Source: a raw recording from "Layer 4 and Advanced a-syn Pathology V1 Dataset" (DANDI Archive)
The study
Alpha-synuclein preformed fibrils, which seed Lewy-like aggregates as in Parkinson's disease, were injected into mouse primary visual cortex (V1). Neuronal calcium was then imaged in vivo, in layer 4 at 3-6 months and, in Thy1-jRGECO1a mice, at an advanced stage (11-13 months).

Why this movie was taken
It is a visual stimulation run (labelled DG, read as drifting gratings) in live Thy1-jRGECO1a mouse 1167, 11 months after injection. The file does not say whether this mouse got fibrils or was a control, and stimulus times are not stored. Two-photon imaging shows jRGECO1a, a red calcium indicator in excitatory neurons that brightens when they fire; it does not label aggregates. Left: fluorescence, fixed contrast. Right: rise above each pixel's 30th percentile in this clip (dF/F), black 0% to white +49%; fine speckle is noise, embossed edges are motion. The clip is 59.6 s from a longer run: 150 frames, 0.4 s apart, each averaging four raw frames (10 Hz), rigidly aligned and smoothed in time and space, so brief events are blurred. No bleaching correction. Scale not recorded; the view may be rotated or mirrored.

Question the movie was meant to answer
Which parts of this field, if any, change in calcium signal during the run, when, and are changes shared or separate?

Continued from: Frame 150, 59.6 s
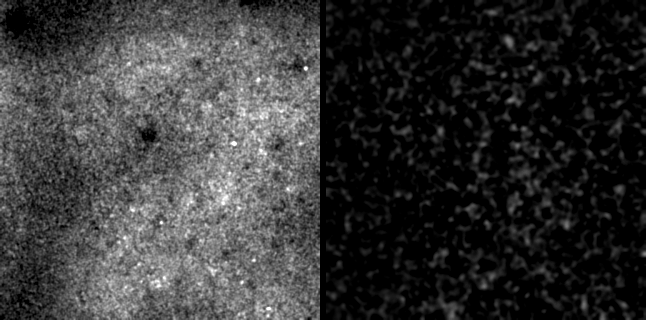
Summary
Excitatory V1 neurons admit calcium when they fire. jRGECO1a reports it in somata and in the neuropil, where many dendrites and axons sum their signals. In this clip the neuropil rose and fell repeatedly. Its two largest waves, about 16% above baseline, crested at 2.0-2.4 and 6.8-7.2 s with a partial dip between; another reached 10% at 38.4 s, and smaller crests came near 14.4, 18.8, 22.4, 26.0, 34.0, 42.8, 48.4 and 51.6 s. Lows fell near 11.6, 35.6, 40.4, 49.6 and 55.2 s. Compact structures, probably somata or cut dendrites, mostly kept their own schedules, and many came back at the same places, so a fixed set of cells took turns. The widest co-activation came at 48.0-48.8 s and was nearly gone by 49.6 s. A smaller group built up together around 51.2-51.6 s and faded site by site. The clip ended quiet at 59.6 s. Shared synaptic drive plus selective recruitment explains this best. Structures also came and went in raw fluorescence, but resting cells can be too dim to see, and dark landmarks held their contrast, so movement in depth was at most a minor contributor.

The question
The movie answers much of this. Signal changed both in the neuropil and in scattered compact sites. The neuropil changes were broadly shared, though the rise at 51.6 s was uneven; V1 neuropil is known to be coherent over at least 200 µm (PMC5519560). Site changes were mostly separate: lower-field structures were raised at 40.4 s while the mesh was low. Sites joined together mainly at 48.4 and 51.6 s. Rises and falls within half a second to a second fit the indicator, whose signal halves in 110-180 ms in V1 of Thy1 lines (PMC6181368). Fixed bright puncta did not brighten in proportion to the two large early waves, so those were not a simple brightness change. Small local movements remain possible. Without stimulus times or treatment, no change can be linked to a particular grating or to pathology.

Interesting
First, a small soma right of centre, with a dark nucleus, brightened in place near 2.8, 6.8, 14.8, 19.2, 22.8, 31.2, 34.8, 43.0, 46.8 and 54.8 s, and weakly near 11.6, 26.8, 40.4, 50.4 and 58.8 s: close to every 4 s, skipping or weakening in some turns. Across the most active sites, power peaked at one cycle per 4 s. The same peak appears in another grating run of this mouse and in one of another mouse, but not in this mouse's spontaneous run or in two further grating runs. A repeating visual stimulus that drives only some cells, on preferred orientations, would do this. My confidence in the rhythm is high, in its visual cause moderate. The stimulus log would settle it.

Second, a bright point beside that soma persists throughout while the soma comes and goes. It could be lipofuscin, or indicator held in lysosomes, as known for jRGECO1a (PMC4846379, PMC6181368). It sits at the top of the display range, so small changes would be hidden. I'm confident that it persists, but unsure what it is. Spectral imaging and later LAMP1 staining would test this. Two further fixed sites lie in a row below the soma and light in changing combinations at 22.4-31.6 s; because one member of the row is a soma, neighbouring cells are more likely than one process.

Third, local signals outlast the mesh at 40.4 and 55.2 s, so some cells probably fire while surrounding input is low. My confidence is high that the signals are local and moderate that they are firing. A calcium-insensitive second fluorophore, with pupil and running records, would separate movement, arousal and firing.

